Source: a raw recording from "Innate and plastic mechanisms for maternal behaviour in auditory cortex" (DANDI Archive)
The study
Mouse pups away from the nest emit ultrasonic distress calls, and virgin females can learn to retrieve them while co-housed with a mother and litter. The authors image calcium in excitatory or inhibitory neurons of female auditory cortex during tones, recorded pup calls and calls morphed in tempo.

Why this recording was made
It is one of many. NV103 (C57BL/6) is a pup-naive virgin never co-housed with pups, a control for hearing calls under the microscope on three consecutive days; this is day 1. Morphed calls with changed inter-syllable intervals were played, but sound times are not stored. One grey panel shows in vivo two-photon imaging of a calcium indicator (type not recorded) in excitatory neurons; a cell brightens as calcium rises with firing. The clip has 228 frames at about 3.9 per second, 0 to 58.11 s, cut from raw frames 99-332 of 1220. A 7-frame (1.8 s) running mean and spatial smoothing blur brief events; fine flicker is photon noise. Contrast is fixed; motion and bleaching are uncorrected. Scale is not recorded; orientation may be rotated or mirrored. No structure is labelled. The clip was not chosen for its content and may be uneventful.

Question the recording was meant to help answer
Do excitatory neurons in a pup-naive female's auditory cortex change their calcium signal while tempo-morphed pup calls are played, and how?

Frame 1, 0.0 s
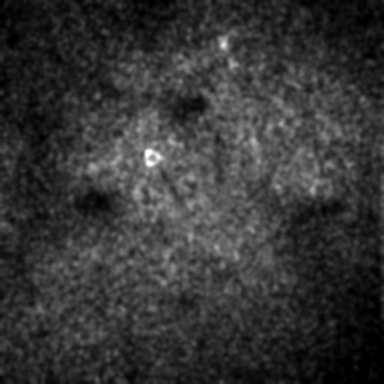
Excitatory neurons of the auditory cortex sit here in a mesh of dendrites and axons, mostly too fine to resolve, that gives the diffuse glow called neuropil. In these cells generally, sound reaches cortex through the thalamus and local connections; spikes open voltage-gated calcium channels, and the indicator brightens as calcium enters, then fades over roughly a second as pumps clear it. Cortical excitatory cells usually fire sparsely, so only a few may respond to any one call. The experiment asks whether this pup-naive female's neurons follow calls whose syllable spacing has been altered, before any experience with pups has shaped them.

At the start most of the population appears quiet: cell bodies barely stand out from neuropil, with a few faint rings. One neuron is far brighter, its indicator filling a thin, roughly triangular shell of cytoplasm around a dimmer nucleus, as expected when the indicator is kept out of the nucleus. It may be firing, but strong expression or chronically raised calcium would look the same in a single frame; only a later rise or fall can separate these. A small bright spot elsewhere is probably a process or part of a soma. The dark, unlabelled patches are probably blood vessels or their shadows.

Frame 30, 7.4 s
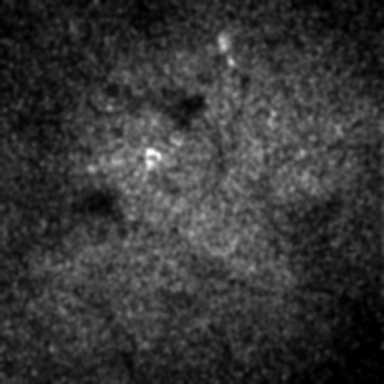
The population stays quiet over these seven seconds: no cell body rises clearly above the neuropil until a very faint ring begins to show near the brightest neuron at 7.4 s, and the neuropil shows no shared brightening of the kind a strong, synchronous response would give. That doesn't show that calls went unheard, because sound times are unknown and one or a few spikes per cell could be lost in the noise and averaging.

The brightest neuron keeps its signal throughout. A single burst of spikes would normally have faded within a few seconds, so heavy indicator expression or persistently high calcium now looks more likely, though sustained firing remains possible. Its ring looks less complete on one side at times, but photon noise alone redraws so thin a shell this much.

The small bright spot rises by nearly a fifth between about 2 and 5 s and is back to its starting level by 6 s. That slow swell could be a modest calcium rise in a process or small cell body. The fainter spot beside it flickers only as much as noise would make it, so the two cannot be said to trade signal.

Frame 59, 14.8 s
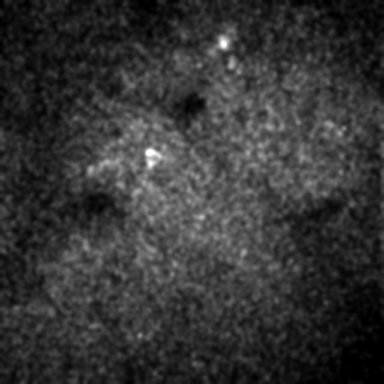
A small neuron beside the brightest cell gives the first good candidate for a brief calcium response. It emerges from about 7.4 s as a small ring, peaks about 40% above its resting level near 8.4 to 9 s, and is almost back by 10.5 s. A short burst of spikes would do this, with voltage-gated channels admitting calcium and pumps clearing it over a second or two; the 1.8 s averaging hides how sudden the rise was. A weak return near 12 s is too small to separate from noise.

The bright spot, well away across the vessel-like gap, rises by about a quarter over the same two seconds and falls with it. Two structures brightening together could share input, or brain state, or a small movement could affect both. Movement is not favoured, because the brightest neuron, lying right beside the responding cell, keeps the same total signal.

That neuron's outline looks triangular, then rounder, and a thin process shows at its base near 11 s, but noise alone redraws a shell and dendrite this faint. The neuropil shows no strong shared rise.

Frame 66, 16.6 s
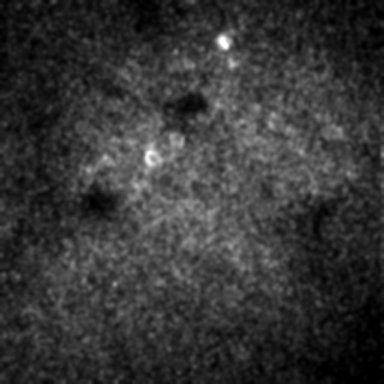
The small neighbour between the brightest neuron and the vessel-like gap begins a second calcium rise here, and it is the same cell that lit up near 8.7 s. It comes out of the neuropil from about 16 s and is a pale ring by 16.6 s, roughly 20% above rest. A ring in the same place, with the same size and a dim centre, is what renewed calcium entry into one cell body would give.

The bright spot swells over the same second, to about a third above its low level, repeating the pairing seen at 8.7 s. A recurring joint rise makes shared input or a shared change in brain state more plausible than chance. A common movement would also link them, but the brightest neuron's total signal is steady.

The vessel-like gaps and the brightest neuron's shell do change outline between frames, though no more than photon noise would make them, so they give no evidence that the tissue moved in depth. The neuropil shows no shared surge.

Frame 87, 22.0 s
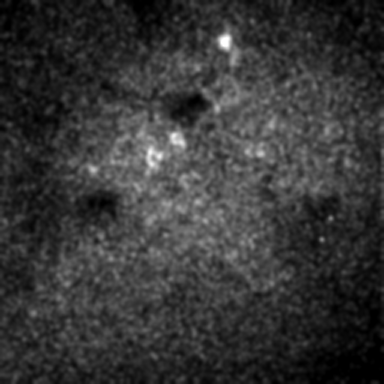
The small neighbour clears one calcium rise and then begins a much larger one. Its signal peaks near 17.2 s, falls almost to rest by 19.2 s, turns up at about 20 s and is some 70% above rest by 22.0 s. A fall over about two seconds suits calcium being pumped out after a short burst. The second climb is larger and still going, so it probably reflects more spikes or repeated bursts.

The bright spot keeps the same schedule: high at 17 s, back to baseline at 19.2 s and nearly half brighter by 21.5 s. This is the third joint rise of the two structures. The brightest neuron, between them and the rest of the field, gains nothing, and the vessel-like gap keeps its outline within photon noise. A shift of the focal plane strong enough to nearly double one cell should have disturbed these as well, so calcium is the better explanation, although a small movement cannot be excluded.

A faint pair of spots in the neuropil across from these cells at 22.0 s is too weak to judge. The population still shows no shared rise.

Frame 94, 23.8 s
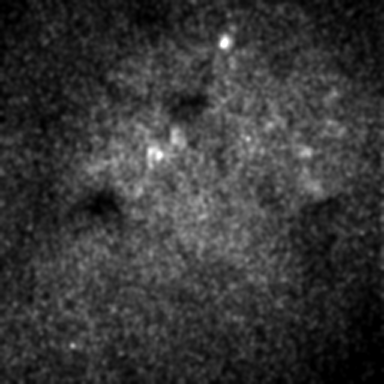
The small neighbour holds its raised calcium while the bright spot starts to lose its own, so the two no longer move together. The neighbour stays about 70% above rest until 23 s and dips only slightly, to between 55 and 60%, by 23.8 s. Holding this level for nearly two seconds needs continued or repeated spiking, because a single burst would already be fading. The spot meanwhile drops from nearly half above its low level to about a quarter. A shift of the focal plane affecting both would not easily produce this split.

A soft patch near the far-side vessel brightens clearly from about 23.3 s, in a place where a small bright structure is faintly visible throughout. It probably shows a brief calcium rise in a process or soma; the weaker patch beside it is less secure.

The brightest neuron keeps its total signal as its thin shell looks more or less closed from frame to frame, and the vessel-like gaps change no more than photon noise would make them. The neuropil shows no strong shared surge.

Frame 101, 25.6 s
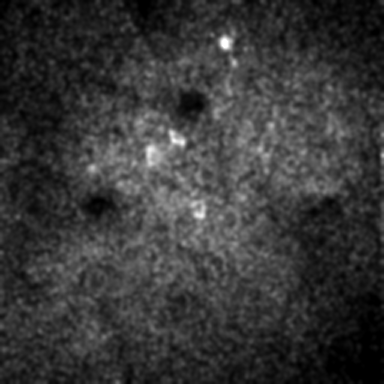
A second excitatory neuron, in the central neuropil, now gives the sharpest calcium event so far. It is barely above the neuropil at 24.6 s and by 25.1 s is a clear ring of cytoplasm around a dim nucleus, about 60% brighter. So abrupt a step, held level to 25.6 s, means that most of the extra light came in a very short time and was stretched by the 1.8 s averaging. A brief burst of spikes fits. The brightening is confined to this one cell body, with no matching change in the brightest neuron or the vessel-like gaps, so sudden movement into focus is a poor explanation.

The small neighbour climbs again over the same seconds, to about 80% above rest at 24.6 to 25.3 s, the highest it has been. The bright spot stays only moderately raised, and the patch near the far-side vessel fades by 25.1 s, so these structures do not rise and fall as one.

The brightest neuron's shell looks less crisp, but its total signal is unchanged. The whole field brightens by only a few percent near 24.8 s; since the dimmest margins brighten too, this need not be neuropil calcium.

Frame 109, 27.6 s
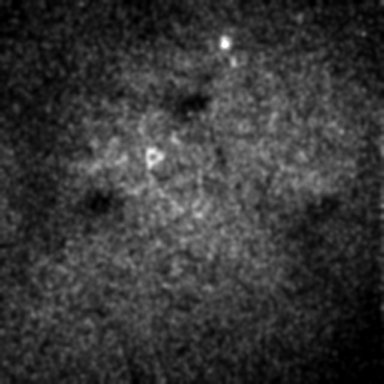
Two excitatory neurons lose their raised calcium here, each on its own schedule. The small neighbour falls from about 80% above rest to about 15% between 25.6 and 27.1 s, a pace that suits pumps and exchangers clearing calcium once a run of spikes ends. The central neuron keeps its clear ring until 26.4 s and then loses about half of its extra signal by 26.9 s. Because the averaging window is 1.8 s long, so flat a top with steep sides means that the strong part of its event lasted only about half a second. It stays about a third above rest afterwards, so some calcium probably lingers, or a little firing continues.

The brightest neuron keeps the same total signal while both cells fade, and the vessel-like gap does not change beyond what photon noise gives. That weighs against a change of focal depth. The dark, capillary-like line and the thin processes seen near 26.6 to 27.4 s are faint enough for their comings and goings to be mostly noise, so they cannot serve as a depth gauge. The neuropil shows no shared surge.

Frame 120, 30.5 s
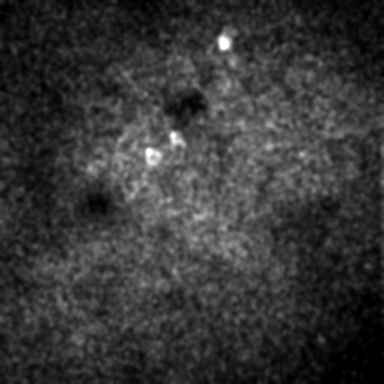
The small neighbour's calcium rises again, its fourth clear event. It rests until about 28.4 s, turns up at 28.7 to 29.2 s and is nearly 70% above rest by 30.5 s. The climb outlasts the 1.8 s averaging window only slightly, so it could be one strong burst or several smaller ones in quick succession.

The bright spot brightens with it, to more than 40% above its low level from 29.2 s, and so rejoins the neighbour after they had separated around 23 to 25 s. The repeated pairing suggests common drive to two structures that otherwise behave separately; which sound or internal state supplies it is unknown.

The central neuron no longer shows a clear ring, yet its signal remains 20 to 30% above rest, as residual calcium or weak continued firing would leave it. The brightest neuron is steady in total signal. Its shell and the vessel-like gap beside it look different from frame to frame, but within the range that photon noise produces, so no change of depth needs to be assumed. The neuropil shows no shared surge.

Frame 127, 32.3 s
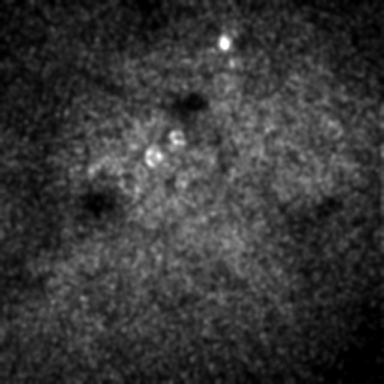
The small neighbour stays strongly active, holding most of its calcium signal. It peaks near 30.7 to 31 s and is still about 55% above rest at 32.3 s. Its bright mass looks like a wedge at first and a paler ring later. A dim nucleus inside bright cytoplasm fits a soma rather than a process, and it occupies the same ground throughout; the finer outline is set by photon noise. The bright spot also stays raised, easing from about half to a third above its low level.

The central neuron's lingering signal goes out over the same interval, from about a quarter above rest to nothing by 32.3 s, which ends the slow tail of its earlier event. So one cell is clearing calcium while another stays high, as separately driven neurons would.

A pale patch that shows near 32.0 s is not that central neuron: it lies closer to the brightest cell and is no stronger than noise. A faint part of a cell across the vessel brightens weakly near 31.5 s. The brightest neuron holds its signal, and the neuropil shows no shared surge.

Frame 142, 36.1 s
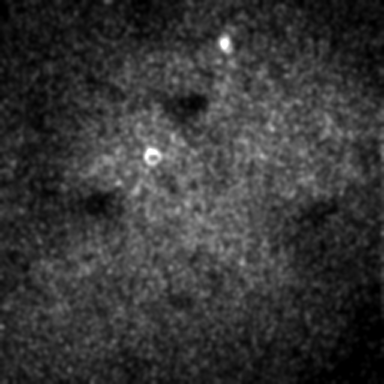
The small neighbour's calcium is cleared here. Its signal falls from about 55% above rest at 32.3 s to a third at 33.0 s and to baseline by 34.6 s, the pace expected when firing stops and pumps bring calcium down over a second or two. The last faint streak is no more than resting fluorescence and noise.

The bright spot does not follow. It stays about 30% above its low level all the way through, so its signal has separated from the neighbour's again. If a drifting focal plane had erased the neighbour, the spot should probably have changed too, and the brightest neuron also stays at its usual level. The vessel-like gap alters no more than photon noise allows. Separate calcium histories in the two structures explain this more simply.

The brightest neuron's ring looks crisper after 34.3 s without a reliable gain in total signal. A small spot across the vessel is clearest near 34.8 s and weak by 36.1 s; it lies on the edge of a faint cell body, and is too brief and dim to call a response. The neuropil shows no shared surge.

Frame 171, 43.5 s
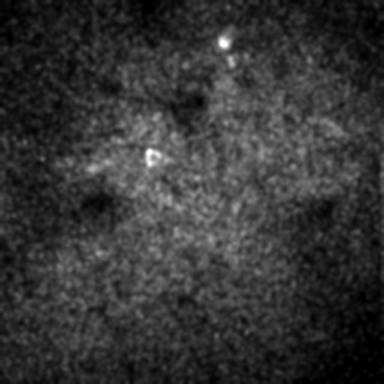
The small neighbour goes through a weaker, slower calcium rise. It lies about 20% above rest from 37 to 40 s, lifts to some 45% near 41.5 s and is close to baseline by 43.5 s. A low plateau followed by a peak suits scattered spikes and then a short burst. Its ring, arc and compact spot are the same cell body seen through photon noise as its brightness changes; they need not be different slices.

The bright spot is raised near 37 s, falls to a tenth above its low level by 39.2 s and recovers only partly by 41 s, so its match with the neighbour is looser here. The brightest neuron stays bright through all of this.

The outlines of the brightest neuron and the vessel-like gap vary as much as a still scene would in this noise, including the short process at one corner and the gap's dark side branch. The thin curved process and streak visible near 43.5 s are at the same limit and cannot be read as activity. The neuropil shows no shared surge.

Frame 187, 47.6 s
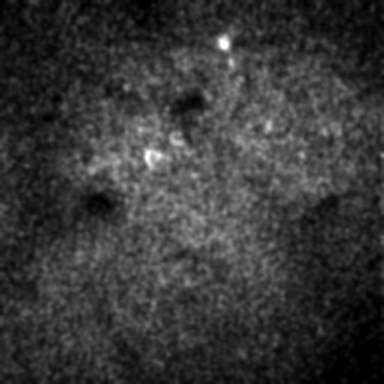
The small neighbour and the bright spot both fall to rest and then begin rising together. The neighbour is at its floor from 43.8 to 45 s, recovers slightly by 46 s and is about a third above rest at 47.6 s, when it shows as a partial ring. The spot reaches one of its lowest levels near 45 s and is also up by about a third at 47.6 s.

A third structure joins them: a spot across the vessel, on the edge of a faint cell body, is at its dimmest near 44 s and distinct by 47.6 s. Three separate places turning up within about two seconds suggests shared synaptic drive or a shared change in brain state. A call could provide it, but sound times are unknown.

The brightest neuron's shell looks patchier near 45.6 s, though its total signal stays within noise, so it neither joins the rise nor shows a clear change of focus. The dark branch of the vessel-like gap and the thin straight neurite are likewise too faint to show movement. The neuropil shows no strong shared surge.

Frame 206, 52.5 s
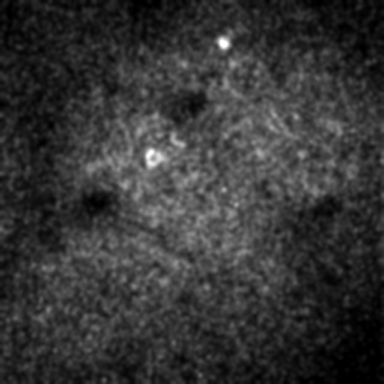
Several structures now share the most widespread calcium rise of the clip. The small neighbour reaches about two thirds above rest at 49.2 s and the bright spot about the same from 49.2 to 50 s, the spot's highest level. The spot across the vessel, on the edge of a faint cell body, gains about half until 50.9 s, and a dim patch near it brightens briefly from about 49 to 50.5 s. Bursts in a few cells receiving common drive would do this. It remains a small subset, and without sound times it cannot be called a response to a pup call.

The signals then fall at different speeds: the neighbour is near rest by 52.2 s, while the bright spot is still about a quarter up. That is more like separate calcium clearance than one shift of the focal plane, and the brightest neuron's total signal holds steady.

The whole field brightens by about 6% near 50 s. The dimmest margins gain at least as much in proportion, so this could be background light and is not good evidence for a neuropil response. The fine strands near 52.5 s are no stronger than noise.

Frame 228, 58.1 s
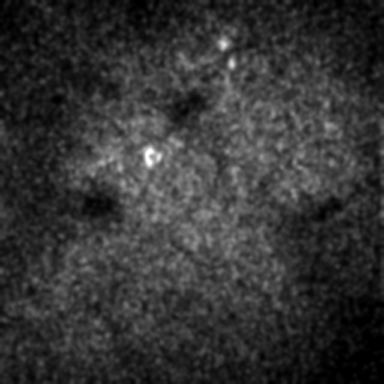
The active structures return to rest and the excitatory population ends the clip quiet. The small neighbour stays near its baseline throughout; the faint patch at its place at 58.1 s is its resting fluorescence. The bright spot loses its last raised signal by about 54 s and sinks to its lowest level of the clip by about 57 s, and the structure across the vessel dims too. The joint decline suggests that whatever drove them together near 49 s has ended, with calcium pumped back to resting levels.

The brightest neuron is unchanged in total signal, although its shell looks compact at 55.3 s and open again at 58.1 s within the noise. Staying bright for the whole clip, it fits heavy expression or chronically raised calcium better than a burst, though sustained firing isn't excluded.

The fainter spot and line beside the bright spot lie along one path, as parts of one process might, but the fainter spot does not follow the bright spot's changes. With no strong neuropil surge and unknown sound times, weak or sparse responses to calls remain possible.

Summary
Excitatory neurons in auditory cortex receive sound-driven input through the thalamus and local circuits. When they spike, calcium enters and the indicator brightens, then fades as calcium is cleared. Over 58 s most of this population stayed quiet, while a few cells or processes showed repeated, probable calcium transients.

A small neuron beside the brightest cell rose and fell several times: about 40% above rest at 8.4 s, 30% at 17 s, 70 to 80% from 22 to 25.5 s, 70% at 30.7 s, 45% at 41.5 s and 65% at 49.2 s, returning near baseline between most of these. A central neuron brightened abruptly near 25.6 s, with its strong phase lasting only about half a second. A bright spot rose with the small neuron near 8, 17, 21, 30 and 49 s but separated from it around 23 to 25 and 33 to 36 s.

The brightest neuron kept its signal from 0 to 58.1 s. Its outline, and those of the vessel-like gaps, varied little more than photon noise would make them, and sideways drift stayed under about a tenth of a cell body. Depth movement therefore has no clear support as the cause of the transients, though small shifts cannot be excluded.

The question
This movie answers the question only in part. A small subset of excitatory neurons does change its calcium signal during the recording, as the frames at 8.4, 22.0, 25.6, 30.5 and 49.2 s show, against quiet frames at 0.0, 19.2, 34.6 and 58.1 s. There is no strong, sustained, population-wide rise; the few-percent lifts of the whole field near 25 and 50 s also appear in its dimmest margins. Sound times are missing, so no transient can be tied to a call or a tempo, and spontaneous firing is an equal explanation. Sparse activity is expected: in awake rat auditory cortex, sounds typically drove high firing in fewer than 5% of neurons at any instant [PMC2214813]. One animal on one day cannot show what being pup-naive contributes, and weak responses could be lost in noise and averaging.

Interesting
First, the small neuron and the bright spot, well apart, often brightened together yet sometimes went separate ways, while the brightest neuron stayed flat. Shared sound input, shared brain state or a residual movement effect could link them. I am confident of the correlation, not its cause. Sound timestamps, pupil and body video, and a red structural marker would separate these.

Second, the central neuron's single half-second event stood out from a nearly silent background. In another recording of the same field on the same day this cell brightened strongly several times, so it is probably a healthy neuron that was mostly silent here. Aligning both recordings to the call schedule would test whether particular tempos drive it.

Third, the brightest neuron barely changed. It could express unusually high indicator, hold raised calcium or fire tonically. Its nucleus stayed dim, which gives no sign of the harmful nuclear accumulation linked to GCaMP indicators [PMC5904127], although the indicator here is not recorded. I am confident of the persistence, not the cause. Cell-attached recording, with a calcium-insensitive red marker, would help.

